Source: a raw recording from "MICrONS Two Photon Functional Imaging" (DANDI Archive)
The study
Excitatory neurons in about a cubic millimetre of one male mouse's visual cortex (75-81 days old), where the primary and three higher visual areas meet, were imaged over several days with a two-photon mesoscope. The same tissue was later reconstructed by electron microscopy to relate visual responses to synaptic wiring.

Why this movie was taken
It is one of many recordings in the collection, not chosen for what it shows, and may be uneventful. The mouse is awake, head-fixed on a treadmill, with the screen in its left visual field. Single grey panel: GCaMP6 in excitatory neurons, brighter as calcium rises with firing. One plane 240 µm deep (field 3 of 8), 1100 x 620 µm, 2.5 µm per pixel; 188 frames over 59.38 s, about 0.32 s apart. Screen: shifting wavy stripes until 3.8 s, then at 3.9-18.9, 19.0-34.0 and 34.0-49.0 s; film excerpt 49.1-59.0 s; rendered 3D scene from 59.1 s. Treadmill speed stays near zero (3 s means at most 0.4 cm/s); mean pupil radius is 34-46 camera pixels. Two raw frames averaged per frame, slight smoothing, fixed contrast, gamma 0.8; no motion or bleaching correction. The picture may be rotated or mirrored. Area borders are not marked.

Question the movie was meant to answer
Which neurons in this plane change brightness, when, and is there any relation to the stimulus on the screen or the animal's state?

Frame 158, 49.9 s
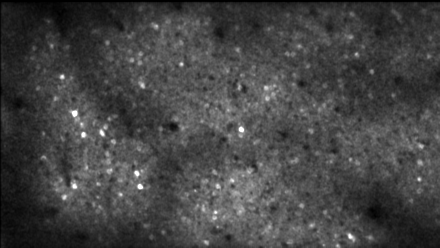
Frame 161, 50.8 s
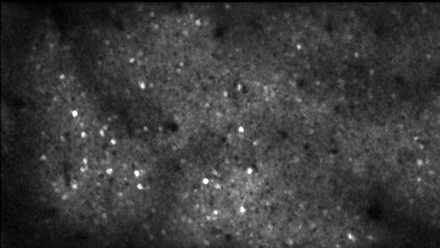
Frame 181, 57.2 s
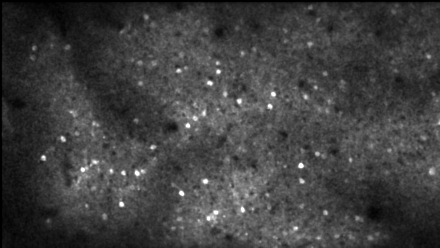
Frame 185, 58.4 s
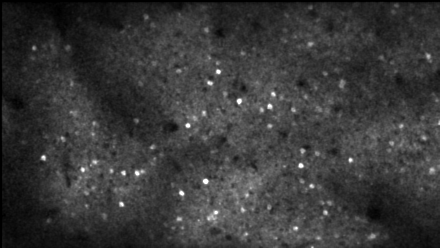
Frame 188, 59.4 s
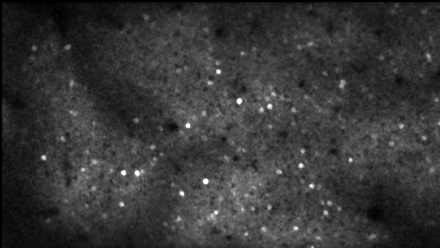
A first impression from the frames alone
Cells bright through much of the stripe period stay bright more than 1.5 s into the film, then go dark, while a new set becomes persistently bright. Several somata bright repeatedly or for long stretches under stripes (a large band-side cell, a band-side cell above it, a low band-side cell, a central cell) are still bright at 49.9 s, and most at 50.8 s. By 52.4 s most are near background, the upper band-side cell follows by about 54 s, and they remain dim to the end. Other somata then stay bright for several seconds. The handover is therefore slower than a simple switch response. Possible causes are film content arriving at later cuts, gradual withdrawal of drive or suppression by the new population, slow calcium clearance after strong firing, a state change (the pupil widens in this period), or a small depth shift. The small movement near film onset and slightly lower gap contrast make the depth shift a serious rival.

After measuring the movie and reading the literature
Different neurons light up when film replaces stripes
When a film clip replaced moving stripes, 28 of the 39 neurons that had been glowing steadily went dark over about one to four seconds, roughly 20 of them in a way that slow fading of the calcium dye could explain, while other neurons lit up.

The observation holds for one film onset in one mouse. Whether the cells return with the next stripes cannot be tested in this excerpt.

When the film replaces the stripes at 49.05 s, the named cells are still bright at 49.9 s, then fade by 52-54 s while other cells become bright for seconds. Of 39 cells persistently bright before onset, 28 went dark and 11 did not; of 26 persistent film cells, 17 came from dark. No stripe window reaches these fractions at any of 8 settings, although three non-overlapping stripe windows already give 20/40, 22/41 and 12/30, so the excess is modest. The population pattern after onset is nearly uncorrelated with that before (0.06; stripe minimum 0.29), while total activity hardly changes.

The idea that the handover is slower than a switch is partly right. For 19-22 of 28 off-cells, drive that ends at onset followed by decay at 1.8-2.2 s is enough, as fits the slow indicator, GCaMP6s. Several of the brightest cells rose again near onset and are clipped by the display until 50-52 s, hiding the start of their fall. Against this reading, 6-9 of 28 cells stay above pure decay, and the slow end of the half-fall times (3.4 s) exceeds simulation (2.1-2.7 s). Six of 28 had lost drive before the film began. Late film drive could explain the tail, but the film's cuts are not in the files.

A depth shift was the serious rival. Texture and dark-hole contrast do change over the first three seconds, and within this movie that boundary is the most different. But the same holes and vessels remain, other movies show changes as large, and cells fade individually while neighbours rise. A small shift may contribute. Pupil size alone does not silence these cells. Decay is not consistently faster in the film (6 of 13 cells), so active suppression is not needed, nor excluded.

All five other movies show turnover of bright cells with similar timing, but only 2 of 10 class changes exceed that movie's own within-class range, so a special effect of changing clip type is not general; natural video turns cells over by itself. None has a usable stripe-to-film change.

Separate, uncorrelated grating and movie responses are published (PMC8397766), as are groups inactivated by gratings (PMC11015011). The source passages and captions searched do not describe the handover. What is left as new is the timing of one transition, most of it indicator decay.

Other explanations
Chance turnover that happened to fall at onset (about 10%). For: one event; 6 of 28 fell before onset; named cells also go dark within stripes ((134,83) for 3.8 s; (129,241) about 19-31 s); within-class turnover in other movies is as large. Against: no stripe window matches it.

Depth or lateral shift as main cause (about 5%; a micrometre-scale contribution remains open). For: texture correlation to the stripe template falls from about 0.79 to 0.70 over 49.5-52 s and keeps slipping to 0.68; dark-hole contrast 0.288 to 0.263; 0.15 px offset; within this movie the onset boundary has the lowest structure correlation (0.84 vs 0.89, 0.92). Against: same holes and vessels in the medians; other movies' boundaries span 0.75-0.89 and include a larger hole-contrast drop, 0.280 to 0.243; block shifts at most 0.3 px; cells fade individually as neighbours rise. No stack was available.

Arousal/state (about 5%): pupil 35-36 to 40-46, treadmill 0.4 cm/s near onset. Against: off-set mean 0.157 in stripes at pupil 41-45, 0.202 at about 35, 0.031 in film. Gaze and other arousal signs untested.

Active suppression (about 5%): faster decay not seen, film faster in 6 of 13 testable cells; in single cells it sometimes was ((127,105) 2.43 to 1.30 s, (77,62) 1.94 to 1.11 s). Inhibition without faster decay is not excluded.

Slow calcium clearance alone: explains most of the fade but not the tail.

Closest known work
Nearest: PMC8397766 (opened; Marks & Goard). GCaMP6s excitatory V1 cells: 48% respond to movie only, 9% to gratings only, 20% to both; response strengths uncorrelated (r = 0.01). Same: largely separate active cells for the two stimulus kinds, in line with the 0.06 correlation here. Differs: gratings not wavy stripes, V1 only, trial-averaged; no transition timing in the passages read. Left as new: only the timing of one transition, mostly accounted for by indicator decay.

PMC11015011 (opened): 'offsemble' V1 cells inactivated by gratings with faster calcium decay. Same: some cells go dark as others light. Differs: no consistent faster decay here.

PMC8397750 (abstract only): sparse episodic responses to natural movies. Same: cells bright for limited episodes. Differs: long-term stability.

PMC8060029 (opened): decay constant larger with GCaMP6s; the passages read give no multi-second burst value.

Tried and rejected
Could the making of the movie have produced it? Single plane, no projection. Averaging two frames (0.32 s) and 0.6 px smoothing cannot create multi-second fades. Fixed contrast does clip bright cells and creates false plateaus. The 59 s excerpt ends before stripes return and holds one onset. Field timing adds up to about 0.3 s uncertainty.

Registration for a jump at onset: sub-pixel only. Structure and hole contrast as depth test: changed, but not outside other movies' range. Faster decay as sign of inhibition: not consistent. Pupil-matched stripes: no silencing. Per-cell last-drive times: noisy (e.g. 54.9 s for (186,74)); simulated pure decay gives false late flags in 3.1 of 28 at tau 1.8 and 11.7 at tau 2.8, so only the group excess is used.

